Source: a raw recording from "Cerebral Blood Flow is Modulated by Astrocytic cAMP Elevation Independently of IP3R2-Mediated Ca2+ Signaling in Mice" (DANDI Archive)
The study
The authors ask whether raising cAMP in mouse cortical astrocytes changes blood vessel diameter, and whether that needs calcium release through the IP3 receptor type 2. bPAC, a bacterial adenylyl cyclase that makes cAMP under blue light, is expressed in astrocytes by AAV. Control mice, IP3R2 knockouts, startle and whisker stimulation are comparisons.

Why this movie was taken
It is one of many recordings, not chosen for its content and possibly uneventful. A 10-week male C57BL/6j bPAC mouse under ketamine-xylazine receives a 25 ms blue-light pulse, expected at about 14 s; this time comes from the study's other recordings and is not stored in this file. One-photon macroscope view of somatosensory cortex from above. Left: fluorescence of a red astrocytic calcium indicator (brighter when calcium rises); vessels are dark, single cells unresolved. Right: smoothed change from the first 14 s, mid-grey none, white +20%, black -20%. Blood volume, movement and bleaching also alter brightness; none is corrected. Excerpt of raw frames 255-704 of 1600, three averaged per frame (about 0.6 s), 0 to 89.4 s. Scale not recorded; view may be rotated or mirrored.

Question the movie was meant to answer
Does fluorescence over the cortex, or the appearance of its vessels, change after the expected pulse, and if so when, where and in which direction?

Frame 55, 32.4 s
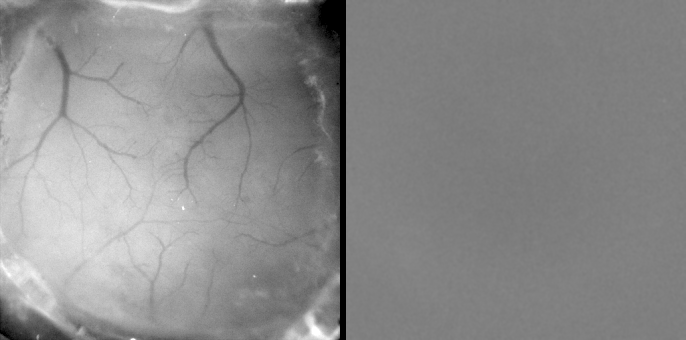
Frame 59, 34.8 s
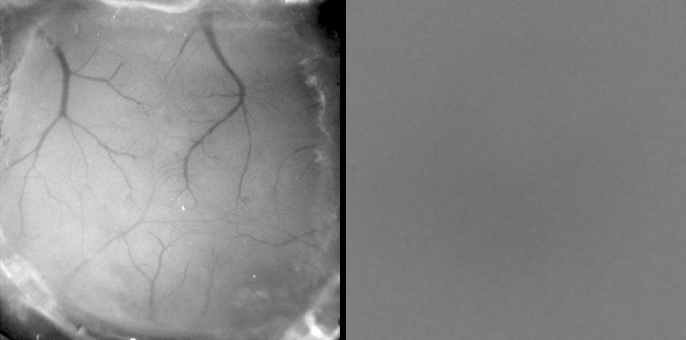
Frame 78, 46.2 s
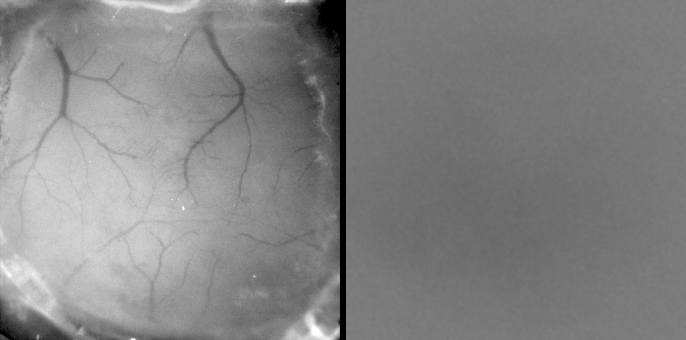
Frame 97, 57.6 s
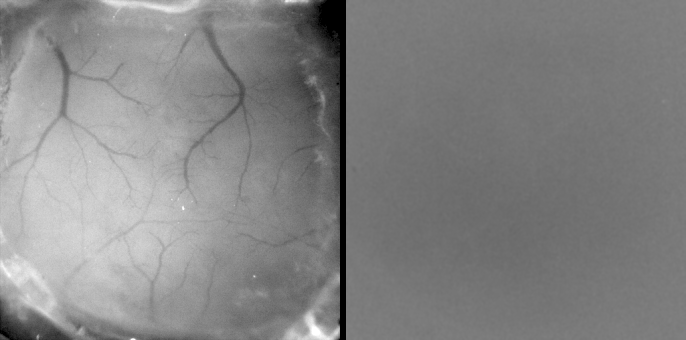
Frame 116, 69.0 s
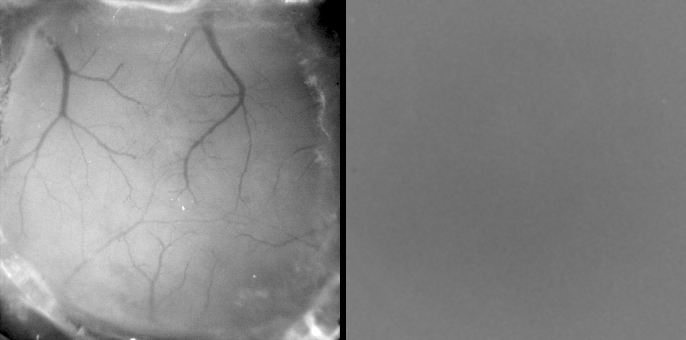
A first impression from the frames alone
The calcium transient is followed by a lasting deficit that mirrors its map and does not recover within the excerpt. Seen: fluorescence over the active cortex crosses baseline at about 32 s, is about 2% below by 34.8 s and about 3% below by 41-43 s. It then stays nearly flat to the end, apart from a later, almost even dimming of under 1%. The notes put the deficit at about a sixth of the earlier rise, place by place. Context from the summary: the control recording dims only slowly, and other bPAC recordings repeat the rise and undershoot. Inference: the responding tissue moves to a new state for about a minute. Astrocytes may hold calcium below rest while stores refill or release is suppressed. Alternatively, capillaries and arterioles too small to resolve may hold more absorbing blood, which would be a vascular answer hidden in the calcium channel. A light-dependent change in the indicator itself is a third possibility.

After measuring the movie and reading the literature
Astrocyte calcium flash leaves a matching, slowly fading shadow
In all five movies of mice whose astrocytes were made to produce cAMP, the patch of cortex that flashed with the calcium indicator afterwards became slightly dimmer than before, in the same pattern and about a tenth to a sixth as strongly; that pattern partly faded within a minute, and whether it reflects low calcium, extra blood or a tired indicator is untested.

What could not be tested comes first: these movies hold no calcium-insensitive protein, no haemoglobin channel, no knockout and nothing after 89 s, so the cause stays open.

Blue light makes bPAC produce cAMP in astrocytes, and seconds later the cortex brightens. The first reader saw it then become dimmer than before. That is real in 5 of 5 bPAC movies and absent in the one control. In the main movie the most responsive fifth rises 15%, crosses baseline at 32 s and is 2.9% low by 39-42 s. The dimming is a negative of the rise, at 0.107-0.169 of its size over the five movies. It survives at a scale of 2-12 pixels in tissue without vessels, where the control shows almost nothing.

'Does not recover' is wrong for this pattern. Its strength falls by 17-45% between 40-50 s and the last seconds in all five movies, and by 18-44% at fine scale, while the control drifts the other way. Recovery is partial; more than half remains. The whole-field level does stay low, but the control also dims by 2.8%. Movies 24, 27 and 19 end near that; 14 and 21 end at -5.2 and -7.7%, so a lasting broad loss is possible in those two.

A loss proportional to the rise, relaxing over about 43-119 s, describes the traces better than a permanent loss, though not down to the noise. Three causes could do this. A red indicator may tire while bound to calcium: jRGECO1a is reported to bleach selectively in that state (PMC4846379), but the indicator here is not named. Astrocytes may hold calcium below rest. Or small vessels may hold more absorbing blood, a known confound (PMC12119086). Against blood, pial vessels do not widen consistently, in a measure that detects an imposed 2%; movie 27's wide vessels read up to 1.2% wider, but the control's reach 0.9%. A bright, weakly responding spot in movie 27 dims little, unless it lies above the cortex. Capillary blood scaled to local bPAC remains possible.

My weights are inference: indicator 35%, calcium 30%, blood 30%, the rest 5%. Motion and display scaling are excluded as far as tested. Excerpting does not create the deficit but makes it look permanent.

The source paper was not found, so whether it plots this is unknown. I found no report of it. The practical lesson is that a red calcium trace after such a surge carries a map-shaped negative tail, and that drift hides its fading.

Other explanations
1. More absorbing blood in small vessels, about 30%. For: haemodynamic occlusion lowers fluorescence of an activity-independent protein (PMC12119086); the study's title says cAMP modulates blood flow; and the whole-field loss beyond control in movies 14 and 21 is broad. Against: pial widths show no consistent widening. They stay within 0.8% (movie 24) and 1.6% (movie 21, narrower) late on; movie 27's wide vessels measure about 0.4-1.2% wider, like the control's (up to 0.9%). An imposed 2% widening reads as a 1.8-1.9% shift in movies 24 and 21, the two tested. The deficit is weaker over vessels than beside them (main 0.84, the rise 0.82), but an unknown camera offset could do that (inference). In movie 27 a bright, weakly responding spot dims little (+5.4/-1.3% against +14.3/-2.8% around it), unless it lies above the cortex. Its deficit/rise ratio is slightly higher than around it (0.235 against 0.195), so proportionality is not exact. Capillary volume or oxygenation scaled to local bPAC is not excluded.
2. Ordinary bleaching or lamp drift, about 3% for the pattern; probably most of the late uniform dimming in movies 24, 27 and 19. The pattern is absent in the control and shrinks.
3. Direct blue-light photoswitching alone, about 1%. The known effect is a transient increase, and the control shows none, if it carries the same indicator.
4. Movement, saturation, splicing or display scaling, about 1%: shifts at most 0.04 px, no duplicate frames in movies 24 and 11, left and right panels agree where unsaturated. Saturation at the peak spoils left-panel vessel measures then, and these are not used.

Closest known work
Nearest opened: PMC4846379 (passages). Same: red calcium indicators, loss selective for the Ca-bound state in one-photon bleaching. Differs: purified protein and neurons. Left as new: a response-shaped, partly fading deficit over astrocyte-labelled cortex after a cAMP pulse.
PMC12119086 (passages): haemodynamic occlusion with GFP. Same: fluorescence falls without calcium. Differs: green, neurons, awake, sensory stimuli.
PMC10487464 (passages): Opto-Gq in astrocytes, macroscopic vessels through thinned skull. Differs: Gq, not cAMP; no undershoot in passages read.
PMC9468035 (passages): astrocyte calcium with haemoglobin imaging; cocaine, GCaMP. It has the control missing here.
PMC12440239 (passages): astrocyte ChR2; depletion of stores and pumps suggested to reduce later spiking; no sub-baseline map.
PMC8019746, PMC13167472, PMC11177117, PMC13355343: passages opened, no matching result seen.

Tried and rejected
Late whole-field level as proof of persistence: rejected for movies 24, 27 and 19, which end near the control; movies 14 and 21 end lower. Resting brightness as driver: rejected in the main movie, inseparable in 21. Broad drift as the cause of the pattern or of its fading: rejected, both hold at 2-12 px and with brightness regressed out. Pial dilation: no consistent widening. Vessel depth as a blood-volume test: dropped, camera offset unknown. Irreversible bleaching: fits late data poorly. Integral against peak of the rise as predictor: not decisive, movie 19 is low on both.
Raw-data handling: averaging three frames and smoothing cannot create a change lasting tens of seconds (inference). Excerpting to 89.4 s does limit the view: it makes the deficit look permanent and hides its end. Baseline is the first 14 s only, after 255 raw frames of earlier exposure, and bleaching is uncorrected.

